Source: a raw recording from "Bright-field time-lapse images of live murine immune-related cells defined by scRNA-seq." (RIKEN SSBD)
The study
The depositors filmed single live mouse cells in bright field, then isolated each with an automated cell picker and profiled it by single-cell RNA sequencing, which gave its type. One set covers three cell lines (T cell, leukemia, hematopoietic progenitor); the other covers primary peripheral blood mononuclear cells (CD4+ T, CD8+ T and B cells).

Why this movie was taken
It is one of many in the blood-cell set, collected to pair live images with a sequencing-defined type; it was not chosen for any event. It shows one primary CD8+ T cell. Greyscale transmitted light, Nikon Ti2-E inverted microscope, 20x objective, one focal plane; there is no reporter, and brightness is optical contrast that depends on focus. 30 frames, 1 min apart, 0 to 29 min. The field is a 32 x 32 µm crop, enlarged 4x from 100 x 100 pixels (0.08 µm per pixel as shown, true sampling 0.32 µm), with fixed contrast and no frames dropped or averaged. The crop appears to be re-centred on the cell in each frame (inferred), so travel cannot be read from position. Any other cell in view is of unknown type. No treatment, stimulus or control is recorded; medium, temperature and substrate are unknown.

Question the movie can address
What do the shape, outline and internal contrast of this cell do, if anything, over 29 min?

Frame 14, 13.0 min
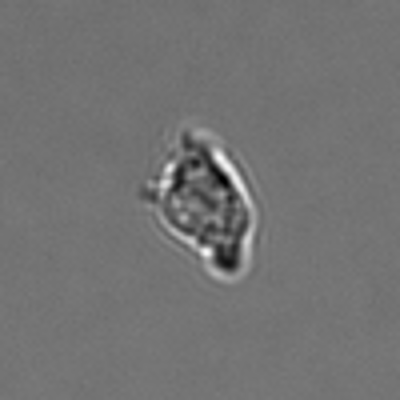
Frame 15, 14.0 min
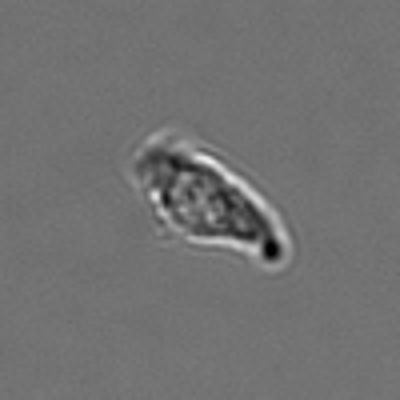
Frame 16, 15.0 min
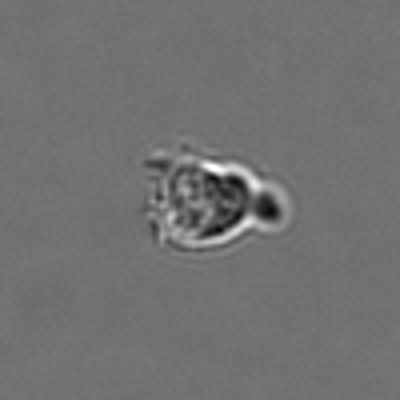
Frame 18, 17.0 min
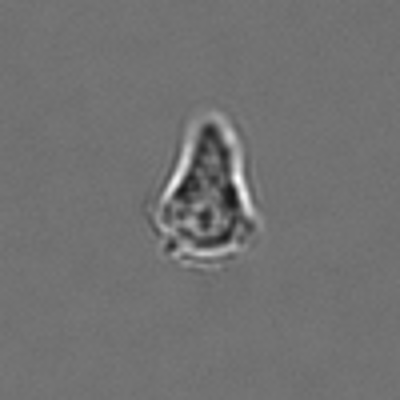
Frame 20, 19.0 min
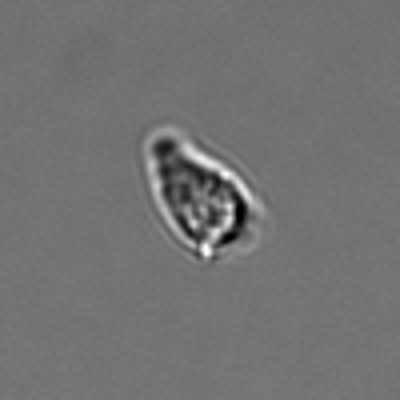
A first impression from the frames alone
The cell's axis rotates in one sense through two separate runs, a possible chiral turning bias. The notes describe each swing alone, but in sequence they share a sense. As displayed, the tail goes from below the leading body, through the side, to above it at 13-19 min. That is roughly 200 degrees with no clear reversal by my rough estimate, though 15-16 min barely changes. After rounding at 20 min the tail restarts at nearly the original angle. It then rotates the same way again at 22-27 min, by roughly 140 degrees. Both runs include one large jump (16-17 and 25-26 min), when the path turned by about 110 degrees. A persistent random walk would often change sign. An intrinsic actomyosin or centrosome asymmetry, surface drag on a rolling cell, or an outside cue could keep one sense (inference). The earlier swings (0-1, 1-2 and 3-4 min) are mixed, so this is two runs in one cell, picked after the fact.

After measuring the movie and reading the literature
Crawling T cell turns both ways, not one-handed
A crawling blood T cell swings its tail the same way round in two episodes, but its recovered path shows left and right turns in about equal number and an apparent opposite turn between the episodes, so two cells give no evidence of a built-in turning preference, though a modest one could be missed.

Two tests the claim needs cannot be run: the true sense of the largest turns, lost at 1 min sampling, and handedness across a population, since only 2 of 6 cells viewed crawl enough. The test that can be run, net turning bias, came out null in 2 of 2.

The first reader saw this CD8+ T cell's tail sweep the same way round in two episodes. The sweeps exist: 197 degrees counterclockwise without reversal at 13-19 min, and 140 degrees at 22-27 min. The second window is trimmed, with small reversals just outside it. A third run, 0-4 min, nets 103 degrees clockwise, so 2 of 3 agree.

The crop follows the cell, but faint background texture can be matched between frames, recovering the path. Two stationary cells give almost no movement; 21 of 28 closure checks pass, and four steps (0, 1, 14, 26 min) have none. The tail lies opposite the step just made, within a median of 11 degrees, so its angle mostly follows the path.

In the path, the first episode is a real turn of about 195 degrees. The cell then appears to turn about 130 degrees clockwise across the rounded frame that the tail analysis skips. The second episode is one 111-degree turn with small turns of both signs around it. The reader's two turns of about 110 degrees are confirmed. Overall, 12 turns are counterclockwise and 9 clockwise (p = 0.31), and no speed cut-off changes this. Plate4_17 has 12 and 8 (p = 0.94).

Several results go the other way. Tail steps are 12 to 4 counterclockwise (p = 0.23). Shuffled tails rarely give two such runs (0.7%), though that test was chosen after seeing them; the longest path arc is not unusual (p = 0.15). Power is only 22% for a 10 degrees per minute bias and 68% for 20. The opposing clockwise turn assumes the shorter way round; if the cell went the long way, the net would be strongly counterclockwise.

Crop rotation and drift could not produce the sweeps, because the background matches by translation alone. Choosing the two windows did sharpen the pattern, and one-minute sampling could hide or reverse the largest turns.

The best account is ordinary wandering by a polarised cell with a trailing tail, probably the uropod (inferred). Causes, including a short memory of turning sense or a preferred heading, are untested. The nearest paper opened reports equal left and right turns in crawling amoebae (PMC2358978); the record reports no motility. Nothing new is established.

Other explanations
Intrinsic chiral turning bias: about 5%. For: both chosen tail runs CCW; tail steps 12 to 4. Against: no significant bias in 2 of 2 crawlers; run 2 path is one turn. Not excluded below about 20 deg/min.
Short memory of turning sense in either direction, giving arcs: about 10%. For: run 1; plate4_17 five-turn extremes +175 and -163 deg; pooled lag-1 tail correlation 0.19, p = 0.08. Against: path turn correlations 0.11 and -0.23; longest arcs not unusual (shuffle p = 0.15 and 0.26).
Preferred heading from an outside cue (flow, gradient, tilt): about 10%, may coexist. For: 18 of 29 steps within 40 deg of -78 deg, and both large CCW turns return to it. Against: post hoc, one cell.
Crop rotation or stage drift: about 1%. Background matches by pure translation and 2 stationary cells show no drift.
Passive rolling or spinning: about 3%. The cell travels at 10-20 um/min in its fast runs, tail behind.
Large jumps taken the long way, or made by a new tail: cannot be tested here; it could strengthen or weaken the claim.

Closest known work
PMC2358978 (Dictyostelium; opened, passages read), nearest: crawling amoebae filmed every 10 s make left and right turns equally often and tend to turn away from the last turn. Same: no left-right bias detected. Differs: organism, 10 s sampling, 4822 consecutive turns in 12 cells; turn-to-turn zigzag memory is not shown here.
PMC3110194 (microglia and a model cell; opened, passages read): zigzag preference in an immune cell; differs in cell and time scale.
PMC2808253 (T cells; opened, passages read): uropod sets the migration axis; microtubule loss gives unstable tails and frequent turning. Same: tail and axis coupled. Differs: drugs, ICAM-1, no handedness test in the passages read.
PMC7237209 (T-cell random walks in vivo; not opened, abstract): undirected random walks, speed coupled to persistence.
PMC10942803 and PMC6527183 (myoblast and endothelial chirality on micropatterns; not opened, abstracts): real cell chirality in adherent patterned cells.
Left as new: nothing established. No paper on single T-cell turning handedness was found in checks.

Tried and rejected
Automatic tail finding by farthest point, skewness and darkest tip disagreed in round or many-pointed frames (5-8, 10-12, 20 min); those were excluded from tail runs and other mis-picks fixed by eye. Plain circular correlation of the background gave weak peaks; masked, overlap-normalised correlation worked. Tail swings at 0-4 min were not counted as path turns because heading stayed -65 to -90 deg, though steps 0 and 1 lack a passing closure. Plate7_14 tail angles were too intermittent. The 0.7% tail shuffle is reported but not taken as significance: it was post hoc, and the corresponding path arc test gives p = 0.15.

